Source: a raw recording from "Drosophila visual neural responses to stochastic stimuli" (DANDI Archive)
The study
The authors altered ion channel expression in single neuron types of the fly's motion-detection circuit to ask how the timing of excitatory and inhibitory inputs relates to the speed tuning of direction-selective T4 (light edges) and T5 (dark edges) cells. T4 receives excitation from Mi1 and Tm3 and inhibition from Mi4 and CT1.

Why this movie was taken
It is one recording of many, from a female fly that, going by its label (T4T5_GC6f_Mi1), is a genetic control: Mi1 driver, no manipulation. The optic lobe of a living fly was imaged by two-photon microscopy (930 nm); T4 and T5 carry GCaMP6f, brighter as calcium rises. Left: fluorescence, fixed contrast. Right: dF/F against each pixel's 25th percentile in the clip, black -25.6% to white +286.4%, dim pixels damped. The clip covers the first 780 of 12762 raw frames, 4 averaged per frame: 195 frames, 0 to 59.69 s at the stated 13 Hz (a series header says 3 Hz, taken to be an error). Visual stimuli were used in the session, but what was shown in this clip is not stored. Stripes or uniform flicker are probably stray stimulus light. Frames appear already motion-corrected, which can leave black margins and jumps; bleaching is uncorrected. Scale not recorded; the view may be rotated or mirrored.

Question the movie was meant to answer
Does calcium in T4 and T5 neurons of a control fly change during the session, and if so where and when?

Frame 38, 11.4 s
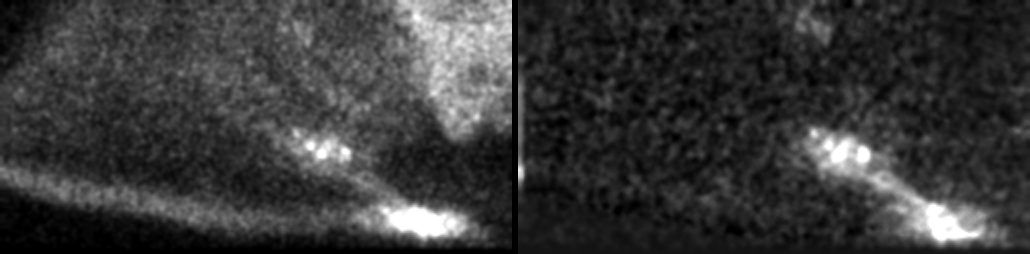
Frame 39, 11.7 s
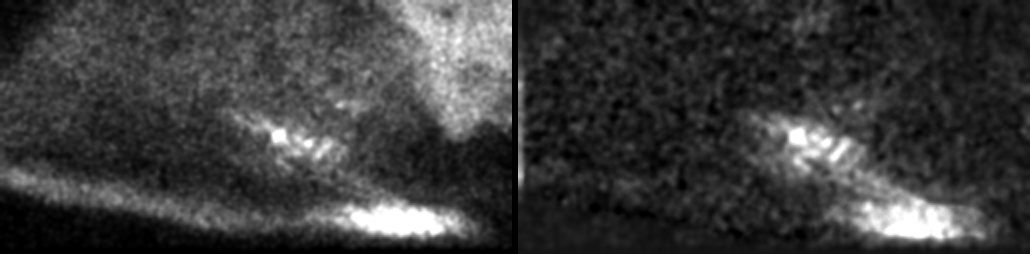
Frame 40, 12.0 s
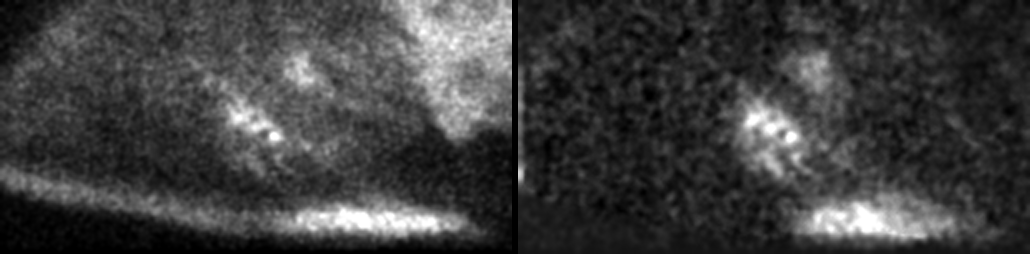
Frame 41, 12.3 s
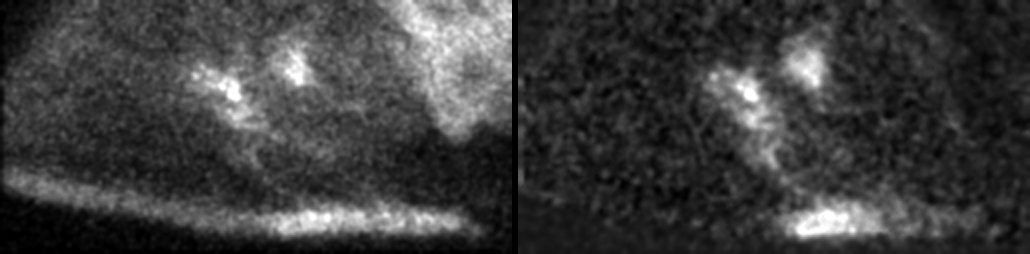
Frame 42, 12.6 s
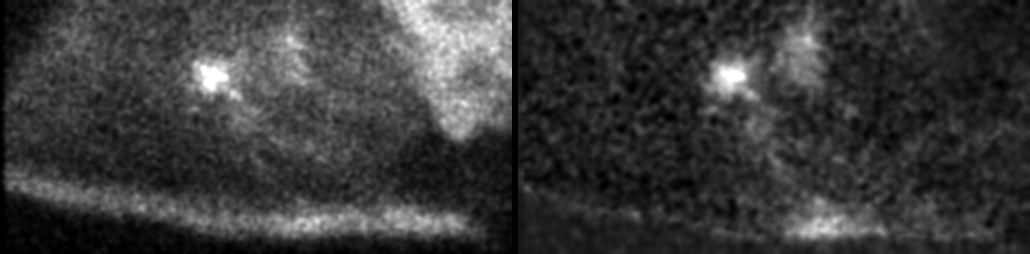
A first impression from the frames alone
T4/T5 activity crosses the arbors in one direction, then about 22 s later in the opposite direction along a laterally offset terminal trail. Seen: from 11.1 s the band peak moves from the outer tip toward mid-band while terminals light successively deeper. From 32.9 s terminals light from the deep border toward the band, and the band peak moves toward the outer tip. The second trail lies between the first main trail and the first episode's deeper patch. Known: T4/T5 subtypes prefer four directions and end in separate lobula plate layers. Inference: two bright edges with different directions recruited neighbouring layers, so layer identity might be read from trail geometry in an unlabelled plane.

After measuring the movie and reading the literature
Two opposite light sweeps activate separate nerve-ending layers
In one fly, a wave of activity crossed the nerve endings of motion-sensing cells one way and, about 23 seconds later, the other way along neighbouring, nearly non-overlapping rows, as would be expected if opposite directions of motion are carried by separate layers.

What cannot be shown comes first. This clip holds one pass in each direction in one fly, with no stimulus record and no layer label. A test meant to read edge direction from the shape of the background light failed for this movie, and a fit to the band alone did not reverse.

What is seen is still clear. In the first episode activity moves along the band from its outer end, x 455 to 302, while terminals light in sequence from (344,158) to the upper border. In the second, terminals light from the upper border down to (324,123), and the band centroid moves outward, 359 to 427, over three frames. In the neuropil the timing gradients are opposed, cosine -0.99, explaining 84-96% of variance; 37 overlapping quiet windows never exceed 16%. The picture did not shift by more than half a pixel.

The terminals differ too. At the same band position they lie 28-30 px apart in all three frames that can be matched, and the strongest 2000 neuropil pixels do not overlap at all. Masks taken from odd frames and read in even frames keep the separation in the neuropil, strongly for the first episode (1.81 v 0.26) and modestly for the second (0.63 v 0.41). The first reader missed that the second episode also has a companion patch, so there are four interleaved territories, two per direction.

Both episodes fall on rises of background light that follow one schedule in five of six flies and weakly in the sixth. Two of five other flies reverse in the same windows; three show no clean wave. In five of five, the two light windows favour partly different pixels. No other fly shows four trails.

The likely cause, which is untested, is two bright edges moving in opposite directions, exciting T4 cells whose terminals end in direction-specific lobula plate layers. Near silence at the dark steps favours T4 over T5 in this fly. Different columns within one layer remain possible, because the stimulus path is unknown.

If so, this is textbook organisation. PMC5582866 maps one preferred direction per layer. PMC8769539 reports retinotopic, on average diagonal, tuning, which could explain two layers per edge. The source paper could not be opened. Frame averaging and baseline choice cannot reverse a wave or displace it by 30 px, but the short excerpt means no repeat could be tested. What remains is a possible method: reading layer pairs and stimulus timing from an unlabelled archived clip, seen cleanly in one fly of six.

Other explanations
1. One layer, different columns. For: neurites are oblique; one trial each; the band signal is a projection through the optical section, so equal band x need not mean equal column. Against: 28-30 px terminal offset at matched band x in 3 of 3 frames, and four interleaved patches. 0.15.

2. Focus or frame shift. For: episode 2 band activity sits about 2-11 px nearer the neuropil. Against: image shift at most 0.5 px; it would not reverse a wave. Axial motion is not measured. 0.05.

3. Spontaneous travelling activity. For: an earlier episode (frames 13-29) precedes the light step, and weak local events occur off the steps. Against: both episodes fall on light steps, and 2 of 5 other flies reverse in the same windows. 0.05.

4. Stray light itself. Against: background change is a few grey levels and spatially broad; the waves are local, reach dF/F above 1 and follow neurites. Under 0.01.

5. T5 contribution to terminals: not excluded, but dark steps evoke almost nothing here.

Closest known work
Nearest, opened: PMC5582866 (Haag, Mishra & Borst 2017). Same: T4/T5 calcium in the lobula plate, homogeneous preferred direction within each of four layers, layers 1-4 front-to-back, back-to-front, up, down, direction selectivity about 0.8 for gratings and for ON and OFF edges. Differs: repeated known stimuli, not a single unlabelled pass.

PMC8769539, opened (Henning et al. 2022). Same: GCaMP6f in T4/T5 terminals, moving ON and OFF edges, four layers, retinotopic tuning maps; average tuning is diagonal, with six subtypes, which could let one edge recruit more than one layer. Differs: quantified across flies.

PMC5047565, opened: cardinal gratings activate specific sublayers; diagonal-selective regions. No wave timing.

PMC13211874, opened: T4 direction selectivity and feedback inhibition; not the same observation. PMC6797552 (second optic chiasm): search result only, not opened. Maisak et al. 2013: cited in PMC5582866, not opened.

Left as new: only that layer pairs and stimulus timing may be readable from one unlabelled archived clip; no new biology.

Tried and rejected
Results against my reading: (a) mirrored stray-light ramps, intended to show edge direction, fitted better in only 3 of 6 movies (302, 893, 908) and worse in main, 080 and 291; (b) a whole-field latency correlation between episodes in main was +0.44, not negative, and was replaced by a neuropil-box fit chosen after seeing it; (c) band-only fit cosine +0.55; (d) 3 of 5 other flies show no fitted wave; (e) the whole-field later-window mask in main is not selective, 0.75 v 0.65; (f) four-trail masks are circular and T2 and T3 respond in both episodes, z 12.4 and 12.6; (g) no other movie shows four trails.

Could processing have made it? Four raw frames averaged give 0.31 s steps, which coarsens but cannot reverse a 6-9 frame wave. Stored frames were already motion-corrected; residual lateral shift is at most 0.5 px, axial motion unknown. The clip is the first 780 of 12762 raw frames, so it holds one pass per direction: excerpting limits the claim and could make a variable response look fixed. The 25th-percentile baseline and 1 px smoothing cannot move a peak 28-30 px. Left-edge border pixels were cropped in the fits. No z projection is stated.

The band depth shift was not read as a sublayer: small and dim.

